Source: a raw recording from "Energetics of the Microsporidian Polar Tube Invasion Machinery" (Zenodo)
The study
The authors study the energetics of the polar tube, the invasion apparatus of microsporidia. In this collection they film live Anncaliia algerae spores in a polar tube firing (germination) assay in media with 0, 0.5, 1, 2, 3 or 4% methylcellulose, a thickener that raises the viscosity of the medium, so that spores can be compared across conditions.

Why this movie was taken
It is one recording of many, spore 7 of the 0% methylcellulose control. There is no fluorescent marker: the single grey channel is transmitted light (exact contrast method uncertain), so brightness reflects refraction and focus. 361 frames, 7.59 ms apart (about 132 per second), 0 to 2.73 s; time 0 is only the clip start. The germination trigger, its timing and the temperature are unknown. Field 58.8 by 16.9 µm, 0.0762 µm per pixel. The authors cropped the clip in space and time around one spore; other spores may be in view. All frames are kept, with light smoothing, 2x enlargement and a fixed contrast curve that boosts faint detail. Anything out of focus or outside the crop may be missed.

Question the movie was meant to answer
What, if anything, does this spore do in medium without thickener, when, how fast and over what distance?

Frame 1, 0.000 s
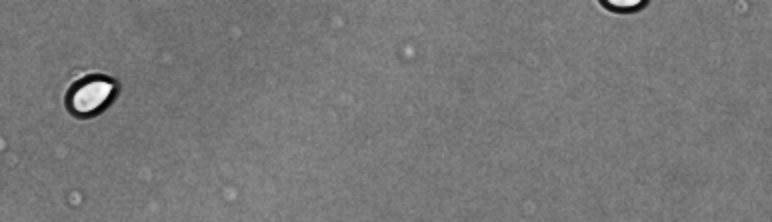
The spore is still loaded: no tube extends from it, and its interior is uniformly bright and refractile inside a dark rim, as expected of a dense, intact, ungerminated spore. It is an *Anncaliia algerae* spore about 4 µm long, a dormant cell of an obligate intracellular parasite. From other work, a rigid wall of protein and chitin encloses the infectious sporoplasm with its nuclei, a polar tube coiled like a spring and anchored at the anterior end, a membranous polaroplast, and a posterior vacuole. On germination, pressure is thought to build, probably by osmotic water entry. The wall then gives way at its thin apical point, and the tube shoots out, turning inside out as it goes, to many times the spore's length. Cargo then travels through it, normally into a host cell.

Here one end tapers to a point where the rim is thinner and greyer; this is probably the anterior pole and likely exit site, although tilt or focus could also weaken the rim. The darker patch near the blunt end cannot be assigned to an organelle. With no thickener, the medium should offer the lowest drag in the series, giving a baseline for firing speed and tube length. A second spore is only partly in view.

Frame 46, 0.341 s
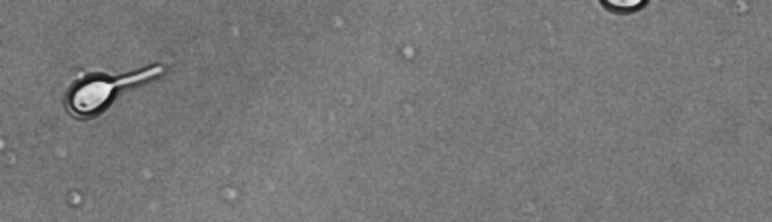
The spore has germinated: its polar tube breaks out at about 0.26 to 0.27 s and is still short, about 4 µm, at 0.341 s. The tube exits at the tapered pole, confirming that end as anterior. It grows to 4 µm at roughly 50 µm/s over its last 53 ms, nearly straight and in line with the exit, as expected if internal pressure drives new tube out at the tip by eversion; the eversion itself is not resolved.

No reliable change in the spore precedes firing. From about 0.11 s a thin grey layer shows outside the dark rim at the blunt posterior end, but the rim of the unfired neighbour thins and greys in the same way while nearby particles sharpen, so slow focus drift explains it better than swelling of the wall. The posterior dark spot is different: it darkens from about 0.30 s, during firing, while the neighbour hardly changes, so it may be a real rearrangement, perhaps of the vacuole or the remaining coils. The body stays bright, so most contents are probably still inside.

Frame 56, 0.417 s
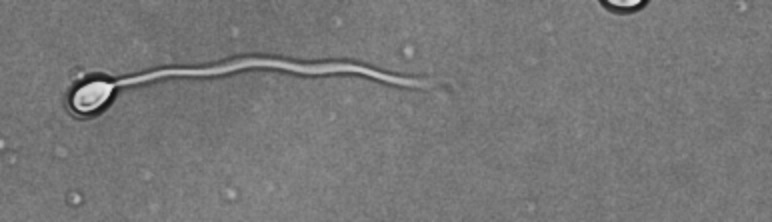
The polar tube enters its fast phase, growing from about 4 to 26 µm in 76 ms. Its tip accelerates from the earlier 50 µm/s to roughly 170 µm/s, then runs at about 300 to 360 µm/s from 0.364 s on, with no slowing yet. The slow start may reflect resistance at the exit or pressure still developing.

The tube already laid down stays almost where it formed: bends appear near the advancing tip and then hold position while new length is added beyond them. This supports eversion, with tube material passing through the shaft and turning out at the tip, over the whole shaft being pushed outward. If so, little of the outer surface slides through the medium, which should limit drag.

The very end looks faint, probably from motion during exposure or leaving focus. Inside the spore, the posterior spot gives way to a broader grey arc, perhaps the vacuole expanding or coils emptying. The interior also greys slightly while the neighbour looks the same, so focus is not the cause and some contents, probably tube coils, are leaving. Most of the body remains bright, so emptying is far from complete.

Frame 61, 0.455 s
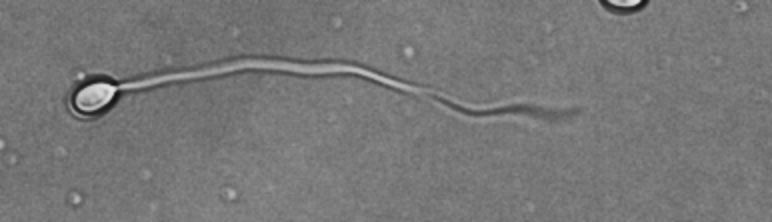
The polar tube is still firing, its visible length growing from about 26 to 37 µm in 38 ms. After roughly 350 µm/s at the start, the apparent tip speed falls to about 200 to 270 µm/s from 0.432 s on. Drag on a longer tube or falling driving pressure could slow it. However, the distal third switches from bright to dark contrast and then blurs, so it is probably climbing or diving out of the focal plane; some growth is then hidden, and the slowing may be partly apparent.

The newest few micrometres are flexible: the tip swings sideways by about 1 to 2 µm between frames. The older shaft also straightens, losing small undulations. As it does so, from about 0.433 s, the spore body lurches roughly 0.2 µm toward its tube and rotates slightly, while the neighbour stays put. The tube therefore seems to pull on the spore, perhaps as buckled shaft comes under tension. The shaft's overall path persists, so eversion at the tip still fits but is not proven. The spore remains mostly bright, and no cargo leaves the tip.

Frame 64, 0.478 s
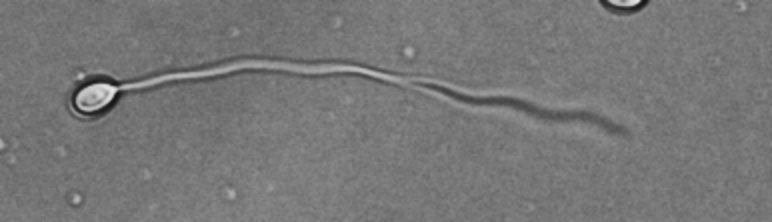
The polar tube is still extending but more slowly, growing from about 37 to 41 µm in 23 ms. Its apparent tip speed is roughly 150 to 200 µm/s, about half the peak. Falling pressure or friction inside a longer tube could explain this. However, the distal part stays dark and soft-edged, so it still lies outside the focal plane and some growth may be hidden by its tilt.

The distal shaft is still flexible: a dip about 8 µm behind the earlier tip moves sideways by roughly 1 µm and flattens, while the proximal half barely moves. Near the tip, a new gentle wave appears by 0.470 s, and its crest stays nearly in place at 0.478 s as tube is added beyond it. This again fits eversion at the tip; the waves may arise as the advancing end buckles against fluid resistance. The spore stays bright with its inner grey arc, and no cargo emerges.

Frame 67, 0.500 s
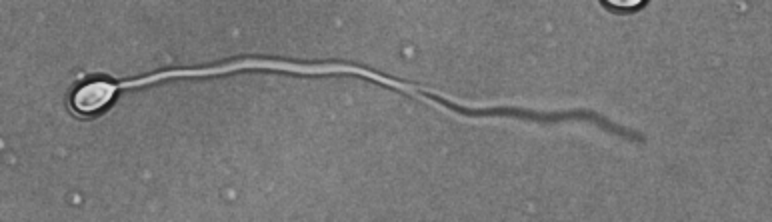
The polar tube nearly stalls: its visible length increases by only about 1.3 µm in 23 ms, to roughly 42 µm. The tip averages about 60 µm/s, against a peak near 350 µm/s. It almost stops until 0.485 s and then creeps on, although some growth may be hidden because the distal tube is still out of focus. Driving pressure may be falling, friction inside the long tube may be high, or little unfired tube may remain; the movie cannot separate these.

The middle of the distal shaft swings sideways by about 1 µm, and its small waves merge into one broad bend, while the proximal half and the wave crest nearest the tip barely move. Relaxation of buckles formed during fast firing would fit this, so the distal tube is still pliable. The spore body settles back by about 0.15 µm, undoing most of its recent lurch toward the tube, so the pull between shaft and spore was brief and elastic. No cargo emerges from the tip, so delivery is not yet visible.

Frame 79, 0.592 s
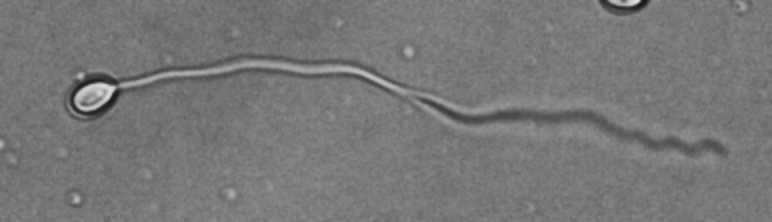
The polar tube keeps firing after its near-stall. It lengthens by about 6 to 7 µm in 92 ms, to roughly 49 µm, with the tip advancing fairly steadily at 60 to 80 µm/s and dipping to about 50 µm/s at the end. That is about a fifth of the peak, so the stall was transient and enough pressure and unfired tube remained to continue. Why it paused is unclear; hidden growth out of the focal plane could contribute.

The newest tube is now wavy. From about 0.53 s the tip swings from side to side, and by 0.592 s the last few micrometres carry waves about 3 µm apart and roughly 0.5 µm high. Probably the emerging tube buckles under compression or follows a helical path seen in projection. Some new length goes into these waves, so forward speed slightly understates growth. The proximal half stays put, which again fits eversion at the tip. The spore remains bright, and no cargo emerges.

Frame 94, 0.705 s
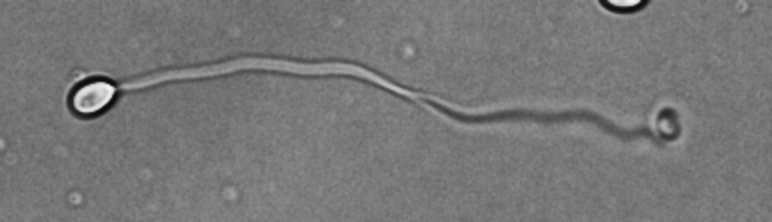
The polar tube stops advancing and its end curls up. Forward reach peaks at about 0.60 to 0.63 s, with the contour near 49 µm. The last few micrometres then turn sideways into a hook by 0.652 s and close into a ring about 2 by 2.5 µm by 0.705 s. The far edge falls back by nearly 4 µm, at roughly 50 µm/s, while the rest of the tube barely moves.

A ring this size can hold about 7 µm of tube, enough to explain the lost reach, so this looks like coiling rather than withdrawal into the spore. Probably the helical waves tighten as axial thrust fades, or tube still emerging buckles instead of advancing; slow growth could be hidden in the coil. The dark knob at the bend is probably tube pointing along the optical axis. Because the hook becomes the ring continuously, the ring is not clear evidence of a sporoplasm droplet.

The spore's heavier rim also appears in the neighbour, so that change is focus. However, the neighbour now looks as it did at the start of the clip, while this spore's centre is distinctly greyer than it was then. Firing has therefore probably removed part of its contents, most simply the tube itself.

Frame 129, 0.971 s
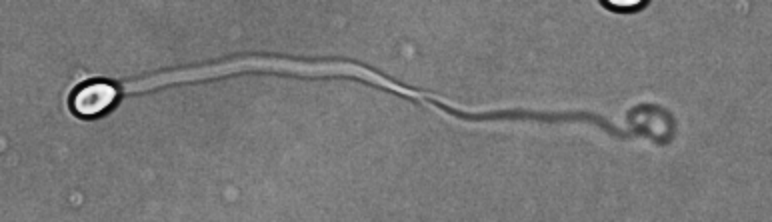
The polar tube finishes rearranging its end and then stops changing. Between 0.705 and about 0.80 s the terminal ring opens from roughly 2 by 2.5 µm to a loop about 3.8 by 3 µm, spreading back toward the spore while its far edge hardly moves. It then keeps nearly the same shape to 0.971 s. The longer outline could hold about 3 to 4 µm of extra tube, so the last stretch may still have been emerging into the coil at around 40 µm/s. A tilted loop turning flat into view would look similar, so that figure is an upper guess. The halt probably means that pressure is spent or the tube fully fired.

The rest of the shaft keeps its path, with no withdrawal, but the spore body creeps about 0.15 µm while the neighbour stays still, so spore and tube are not fully slack. The proximal tube looks slightly broader, but a small focus drift could explain this, so it does not show cargo passing. The spore's inner grey arc is now a compact spot, and no droplet forms at the end: sporoplasm delivery remains unseen.

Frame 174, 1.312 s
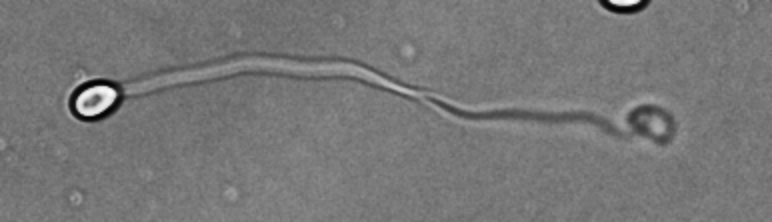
The polar tube is in a static phase: it neither extends nor withdraws measurably over these 0.34 s, so it has now held its length for about half a second, longer than its whole fast phase. Its shaft keeps the same bends from spore to loop, which suggests the fired wall can hold its shape once thrust has gone. At the end, the stretch entering the loop gradually fades and the loop's outline softens, while its far edge stays put. Probably the free end drifts or tilts slowly in depth, and this is not evidence of new tube or cargo.

The spore is not quite idle. It creeps another 0.15 µm or so, and its inner grey spot darkens a little while the neighbour's focus stays constant. Slow passage of contents into the tube would fit, but tilting of the moving spore could look the same.

In earlier work, elongation is followed by a static phase in which sporoplasm passes along the tube before it emerges (PMC10381864), and in another species the tube then shortens (PMC10931468). The pause fits here; no droplet or clear shortening is visible, and cargo inside the tube could be missed.

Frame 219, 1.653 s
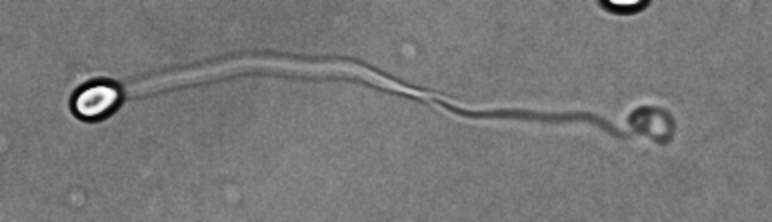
The fired polar tube stays at rest: it neither lengthens nor withdraws over another 0.34 s, so its shape has now held for about 0.85 s. The shaft keeps its bends and the terminal loop its far edge, as expected of a tube wall that holds its form without continued thrust.

The late change is optical: the proximal tube broadens and fades while the distal tube sharpens, and the spore's rim thickens slightly, all pointing to a small focus shift. The opposite responses support a tube sloping through depth, with its two halves on either side of focus, so its projected length slightly understates the true one. The stretch entering the loop also becomes clear again, so its earlier fading may have been focus rather than drift of the free end.

The spore keeps its bright interior and central grey spot, and no droplet appears at the loop. Cargo delivery and shortening remain unseen, though transparent cargo inside the tube could escape detection.

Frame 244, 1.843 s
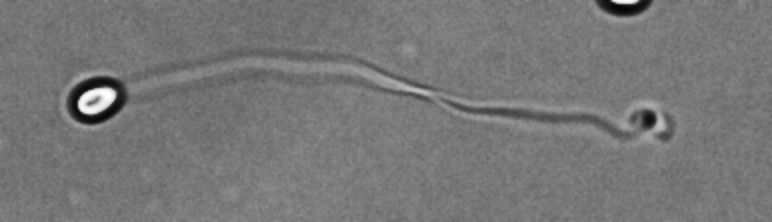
The fired system moves abruptly after about a second at rest. Between 1.829 and 1.843 s a compact, dark, round body about 1.2 to 1.5 µm across appears at the free inner end of the terminal loop, roughly 1.6 s after firing began. In the same frames the middle of the distal shaft begins to snap sideways, by about 0.25 µm, while the loop's upper and far sides fade. The neighbour does not change, so this is a real mechanical event along the tube and not a focus shift.

The body could be the first sporoplasm leaving the open end: the whole firing sequence has been put at about 1.6 s in this species (PMC10381864). However, a tube segment swinging to point along the optical axis also looks dark and round, as the hooked end did at about 0.68 s, and sudden release of strain in the coil would move end and shaft together. In another control spore of this series, discharge makes a round droplet and strips the whole tube of most of its contrast. Here the tube stays dark, so full discharge has not happened and cargo release is only possible.

The spore itself is unchanged.

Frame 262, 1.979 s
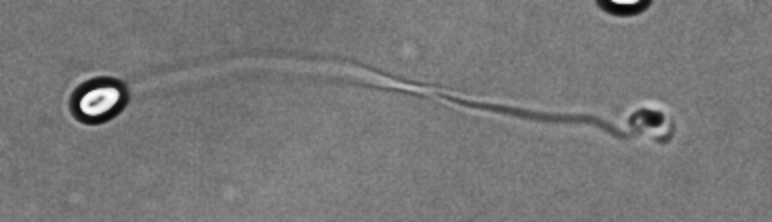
The tube completes a quick rearrangement and partly straightens. The middle of its distal shaft finishes snapping sideways by 1.87 s, about 0.5 µm in all within some 40 ms, removing its bend. The spore moves about 0.2 µm toward the tube from 1.85 s on, while the neighbour stays put. Relief of stored strain, with the shaft drawing slightly tight, fits both.

The dark body at the free end persists. It is compact and round at 1.865 s, stretches sideways to roughly 2.4 by 1.2 µm by 1.888 s, then nearly holds that form to 1.979 s beside a brighter halo. A free membrane-bound droplet should round up, so the elongation favours folded or upright tube, or cargo held by the loop; the frames cannot separate these.

The proximal half of the tube loses about a third of its contrast between 1.85 and 1.91 s, with the neighbour's focus unchanged. Contents may have moved out of it, though its sinking in depth as the shaft straightens would look similar. The distal half dims only by about a tenth. In another control spore, discharge cuts tube contrast by more than half along its length and drags the spore several micrometres, so this is at most a partial release.

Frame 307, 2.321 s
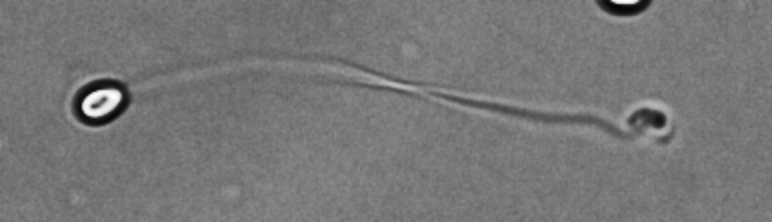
The system settles into a second quiet phase after the brief rearrangement: the dark body at the tube's end persists but barely grows over 0.34 s. Its darkest part softens and joins the arm of the loop beside it in one comma-shaped outline, about 2.5 to 3 µm across. If this is sporoplasm, release has paused, with the cargo still attached to the coil. Its failure to round up, and a distal tube that stays dark instead of going pale as an emptied tube does in another control spore, make folded or upright tube at least as likely.

The spore creeps a further 0.2 µm or so toward its tube, steadily across the interval, while the neighbour stays put. This gradual movement does not look like a single discharge jolt; weak tube tension or loose attachment with drift would fit. The far end does not retract, so shortening is not established. The shaft keeps its newly straightened route, and its sharpest stretch moves about 1 µm toward the spore, consistent with a small tilt or focus change. The spore stays bright, its inner grey spot slightly crisper.

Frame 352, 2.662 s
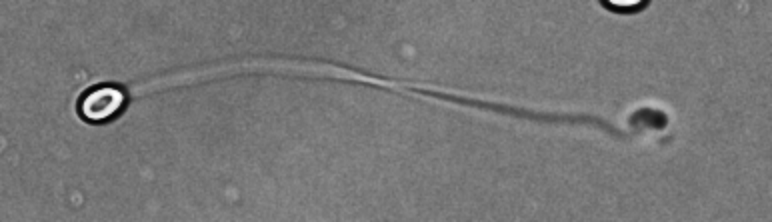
The fired system stays nearly at rest: the polar tube neither extends nor withdraws visibly, and the dark body at its end stays in place without clear growth. The body is still a darker round lobe joined to a curved arm, together about 3 µm long, while the remaining loop fades. Sporoplasm settling into a droplet should lose this shape, so folded tube remains a strong alternative and delivery is unproven.

Within the spore, the central grey area widens steadily and the dark rim thins. The neighbour's rim also thins and the proximal tube sharpens, so a slow focus shift explains most of this. It does not explain all: when the neighbour last looked like this, at about 1.5 s, this spore's centre was brighter and its proximal tube stood out more. Both have therefore probably lost some material, or tilted, since the rest phase.

The tube's sharpest crossing moves another 2 µm or so toward the spore, as expected of a tube sloping through depth. The spore creeps 0.1 to 0.2 µm farther toward its tube while the far end holds, so any shortening is slight.

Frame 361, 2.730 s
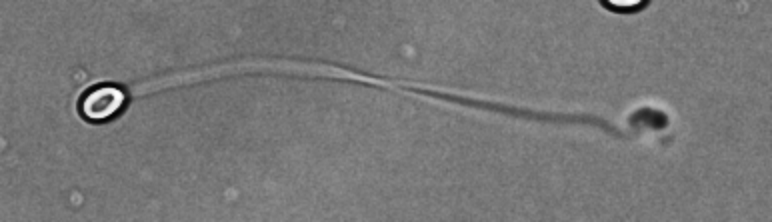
The fired spore and its tube remain at rest to the end of the clip: over these 68 ms the tube neither extends nor shortens, and the body at its end neither grows nor detaches. That body still has a darker lobe joined to a curved arm, so folded tube remains a serious alternative to sporoplasm. The middle of the spore's grey interior lightens slightly, probably through the continuing focus drift and not renewed emptying.

Overall, without thickener, this spore began firing at 0.26 to 0.27 s, peaked near 350 µm/s and laid down about 49 µm of visible tube within roughly 0.35 s, with perhaps a few micrometres more coiling at the end by 0.8 s. After about a second of rest, a dark body appeared at the tube's end at 1.83 to 1.84 s as the distal shaft snapped straighter. It may be a little cargo, but the distal tube still looks filled. A rounded droplet, emptying of the whole tube and marked shortening were not seen; they could occur after recording stops.

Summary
A dormant *Anncaliia algerae* spore stores a coiled polar tube that, in other work, is driven out by internal pressure, everts and carries the sporoplasm to a host. Here the tube broke out of the tapered anterior pole at 0.26–0.27 s. It started near 50 µm/s, peaked near 350 µm/s by 0.36–0.42 s, nearly stalled at about 0.48 s, then crept on at 60–80 µm/s. Older shaft stayed largely in place while the tip advanced, as eversion predicts, although the spore lurched about 0.2 µm toward the tube at 0.43–0.46 s and mostly settled back. Forward extension ended at 0.60–0.63 s; the end then curled into a loop that settled by 0.8 s. After a second of rest, a compact dark body appeared at the tube's end at 1.83–1.84 s. At the same moment the distal shaft snapped about 0.5 µm sideways and straightened, and the spore then moved toward it. The body may be a little sporoplasm or tube seen end-on. No separated droplet was seen, and the distal tube never went pale.

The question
Without thickener, this spore fired fully enough to lay down about 49 µm of visible tube, some twelve spore lengths, within roughly 0.35 s. The first 42 µm took little more than 0.2 s. The movie answers clearly whether and when it fired (intact at 0.000 s, long tube at 0.478 s). It answers speed and distance partly: the tube slopes through focus and its end coils (0.971 s), so both are projected estimates and a few micrometres may be hidden. Cargo release is possible, not proven (1.843 and 2.730 s). Delay from the trigger is unknown, and one control spore cannot show an effect of viscosity.

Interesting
First, the abrupt event at 1.83–1.91 s joined the dark body, the shaft's snap, fading of the proximal tube by about a third, and a spore shift, with the neighbour unchanged. In another control spore (spore 12), discharge cut tube contrast by over 60%, formed a round droplet and dragged the spore several micrometres. Here the distal tube dimmed by about a tenth. The mechanical event is certain; partial cargo release has low to moderate confidence, since release of strain in the coil could do the same. Labelled sporoplasm would decide.

Second, extension nearly stalled, then resumed slowly with waves and coiling. Internal friction, falling pressure or buckling could cause this. The slowing is fairly certain, but the stall may be hidden growth in depth. Fast three-dimensional tracking would separate them.

Third, compared at moments when the neighbour looks equally focused, the spore's centre greyed during firing, during the rest phase, and again by the end. The spore also crept about 0.3 µm between 0.74 and 1.5 s and about 0.6 µm after 1.84 s, mainly toward its tube, while the distal bend held. Slow emptying and slight shortening would fit. Confidence is moderate for the greying and creep, low for the cause, since tilt could mimic both. The faint posterior layer before firing appeared in the neighbour too, so it was focus and not swelling.

